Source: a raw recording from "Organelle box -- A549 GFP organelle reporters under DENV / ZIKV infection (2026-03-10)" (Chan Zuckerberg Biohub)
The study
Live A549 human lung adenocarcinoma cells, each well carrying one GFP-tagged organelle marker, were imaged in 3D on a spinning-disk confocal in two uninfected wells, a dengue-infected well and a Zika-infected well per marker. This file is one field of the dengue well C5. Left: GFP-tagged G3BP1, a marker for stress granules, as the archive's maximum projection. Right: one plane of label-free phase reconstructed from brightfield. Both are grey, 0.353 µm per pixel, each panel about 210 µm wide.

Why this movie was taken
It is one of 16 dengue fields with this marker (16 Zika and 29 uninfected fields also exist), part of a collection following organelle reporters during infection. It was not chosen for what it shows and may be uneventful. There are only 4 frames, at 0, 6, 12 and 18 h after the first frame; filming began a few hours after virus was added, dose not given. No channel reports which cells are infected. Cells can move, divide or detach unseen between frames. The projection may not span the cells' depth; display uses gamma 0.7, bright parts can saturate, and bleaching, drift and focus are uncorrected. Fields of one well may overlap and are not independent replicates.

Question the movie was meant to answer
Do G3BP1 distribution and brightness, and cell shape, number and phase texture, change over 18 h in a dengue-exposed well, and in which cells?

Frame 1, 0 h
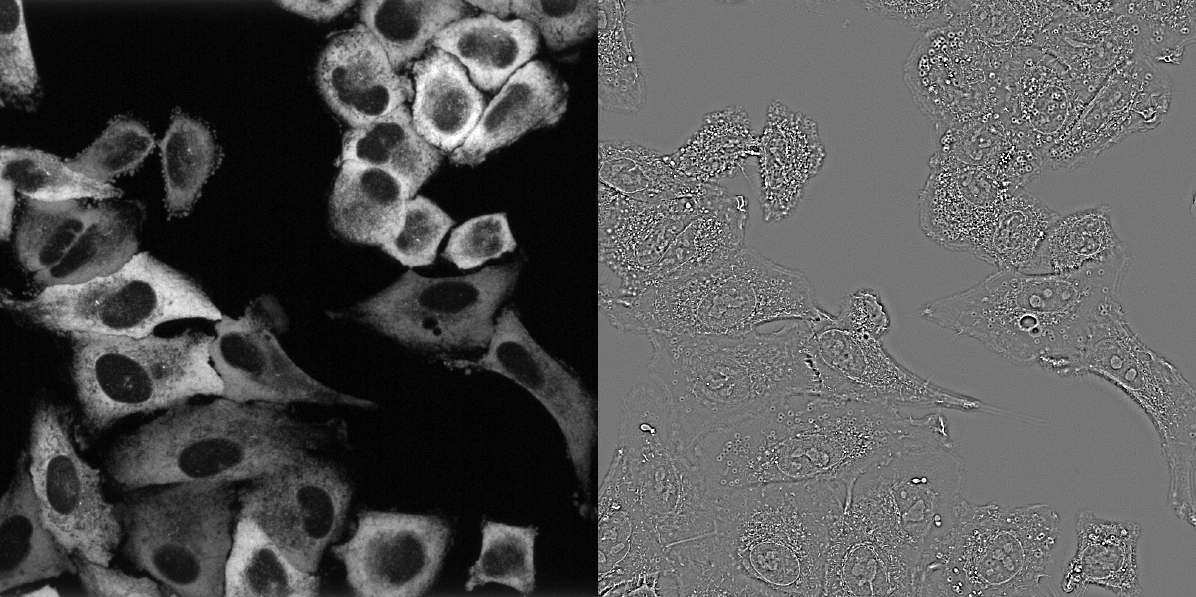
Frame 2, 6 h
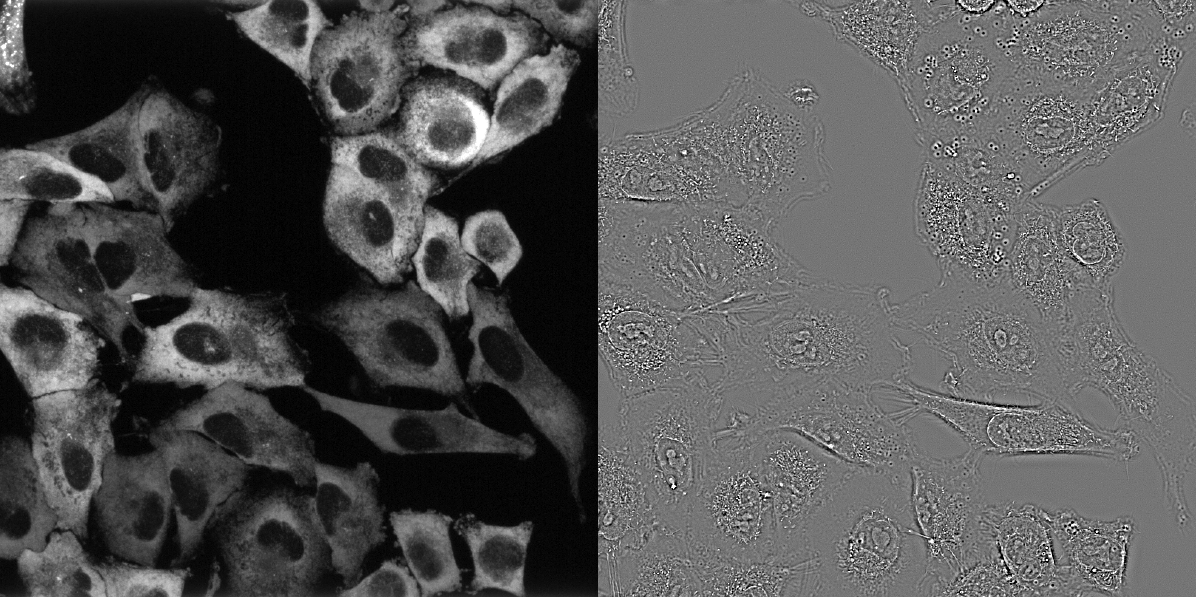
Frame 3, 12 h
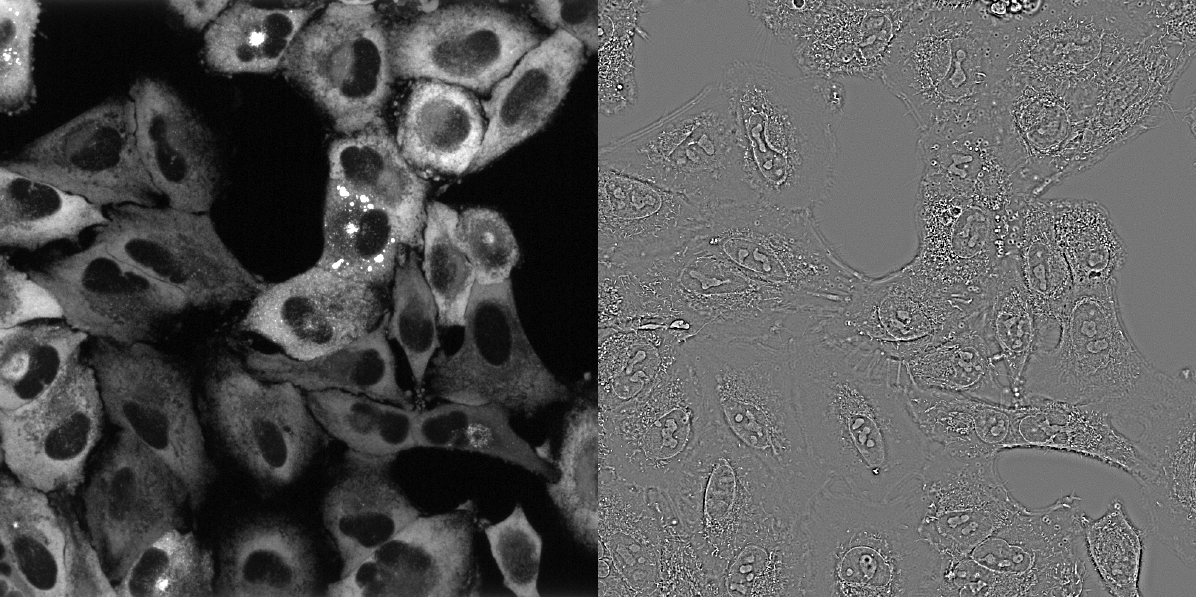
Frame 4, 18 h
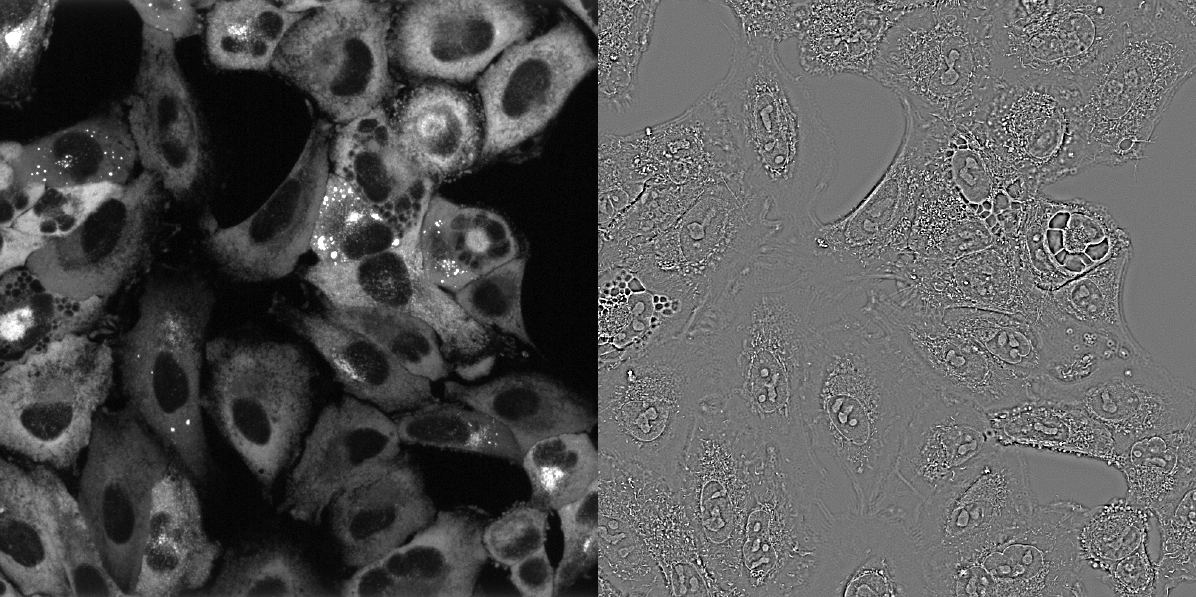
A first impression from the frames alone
Abrupt large vacuolation in a minority of cells, with a G3BP1 mass at its centre in two of them. Smooth, sharply bounded compartments that exclude G3BP1 crowd three cells at 18 h but were not evident at 12 h. In the small rounded cell they press against each other with flattened walls around a central G3BP1 mass. In two cells a G3BP1 ring, spot or mass preceded the vacuoles; the third vacuolates without clear foci. This raises a paraptosis-like or endolysosomal swelling state linked to, but not strictly dependent on, G3BP1 gathering. Uninfected fields reviewed earlier lacked such vacuoles, but wells are few.

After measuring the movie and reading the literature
Some dengue-exposed cells fill with large clear vacuoles
Between 12 and 18 hours three cells in a dengue-exposed field filled with clear, sharply edged bubbles; two of them already had a clump of the stress-granule protein G3BP1, but most cells with such clumps did not fill with bubbles, so the clump does not by itself explain them.

The link to G3BP1 came out weak, and vacuole origin could not be tested. No channel marks virus, ER or lysosomes, and across three dengue fields only about 4 of 25 cells with a juxtanuclear G3BP1 mass, ring or granule cluster were clearly vacuolated at 18 h.

The vacuolation itself is real. In 3 of 3 named cells, compartments that exclude G3BP1 also appear in the independent single-plane phase as smooth, bright-rimmed spaces, pressed flat in the round cell. They are not evident at 12 h; with six-hour frames, "abrupt" means only within that interval. Projection can hide small vacuoles or overlay cells but cannot create the phase rims.

In 2 of these 3 cells a G3BP1 structure came first: the round cell's mass was 2.3 times cytoplasm at 12 h, and the left cell had a ring that became a partly saturated mass. The upper cell had only haze, about 1.2. The round cell loses its boundary with a granule-bearing neighbour by 18 h, so overlap, engulfment or fusion is possible.

The vacuoles repeat in 2 of 2 further dengue fields, making 8 clear cells in one well. One Zika field has a doubtful case; 0 of 2 uninfected fields have such large vacuoles. Scoring was by eye and unblinded; four automated measures missed visible vacuoles or failed to separate controls.

Of the 8 vacuolated cells, 4 have a clear mass, one is doubtful, one has haze and two are cut by the border. A mass is therefore not sufficient, and a bright one seems not necessary. In DENV_10 one cell shows crescent and vacuoles together at 12 h. Both features may simply belong to infection; causation is untested. Nor is death shown: that DENV_10 cell was still attached at 18 h, so "paraptosis-like" describes appearance only.

The best reading, an inference, is ER-type cytopathic vacuolation in some infected cells, with endolysosomal swelling still open. For Zika, published work already describes ER-derived vacuoles, G3BP1 with replication complexes and perinuclear convergence of replication compartments. The nearest opened source is the review PMC6971992. What remains new is a live example from a dengue well, with G3BP1 followed in the same cells; the search was short and the record has no paper.

The useful next step is to stain ER, lysosomes and viral antigen, and to score mass and vacuole order blind in all fields, for longer than 18 h.

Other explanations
1. Endolysosomal or macropinocytic swelling (about 25%). For: large, rounded, low-density compartments pressed flat. Against: nothing decisive; untested without LAMP or dextran.
2. Virus-independent stress or well effect (about 12%). For: one dengue well; no infection marker. Against: two uninfected fields in two wells, same imaging, lack large vacuoles.
3. Lobed nuclei mistaken for vacuoles (below 3% for the three cells). Lobed nuclei are common and do mimic vacuoles in GFP (for example DENV_12 #13, a check, no phase rims), but the three cells have rimmed phase compartments.
4. Cell-in-cell, overlap or fusion for the small round cell only (about 25% for that cell). For: lost boundary, two nuclei, enclosed shape. Against: not seen in the other two.
5. The G3BP1 mass causes or predicts vacuolation. Causation is untestable; as a predictor it does poorly, about 4 of 25 at 18 h. Later vacuolation of the rest cannot be excluded because filming stops at 18 h.

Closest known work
Nearest opened: PMC6971992 (passages), a review stating that Zika infection forms extensive ER-derived cytoplasmic vacuoles ending in paraptosis-like death, citing Monel et al. 2017 EMBO J (searched for, not retrieved or opened). Same: massive vacuoles in flavivirus-infected cells. Differs: Zika, no G3BP1. What is left as new: only the live dengue-well A549 example with G3BP1 followed in the same cells.
PMC7508361 (passages): Zika-infected human myoblasts show strong vacuolation by electron microscopy at 48 h, without caspase 3/7 activation. Differs: virus, cell type, fixed cells.
PMC6613768 (passages): G3BP1 localises with Zika replication complexes (dsRNA, NS5) in Huh7 cells. Supports the mass as replication site; fixed, Zika, no vacuoles in the passages read.
PMC10754076 (passages): live Zika-infected HeLa cells show ER clusters converging into perinuclear main replication compartments. Similar position; ER marker, not G3BP1.
PMC10830107 (passages): G3BP1-dependent condensation of Zika and West Nile RNAs antagonises replication.
PMC8121593 (abstract only): dengue exposure vacuolates monocytic phagocytes in whole blood; different cells, no viral replication measured.

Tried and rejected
Four automated measures failed and carry no weight. Phase-basin counts gave 40 in this field at 18 h but also 29 in an uninfected field. Clustered GFP holes scored this field lower at 18 h (9) than at 12 h (24), missing visible vacuoles. Closed phase rims found almost nothing. A whole-field mass score was dominated by cell edges and scored controls as high. Local ratios in a check include neighbours and vacuoles in the reference and are approximate. The per-cell tally is by eye, unblinded, on hand-picked candidates, so it gives no prevalence among all cells and was not made in the controls. Two further decoded folders seen in the listing were not used because of the five-movie limit.

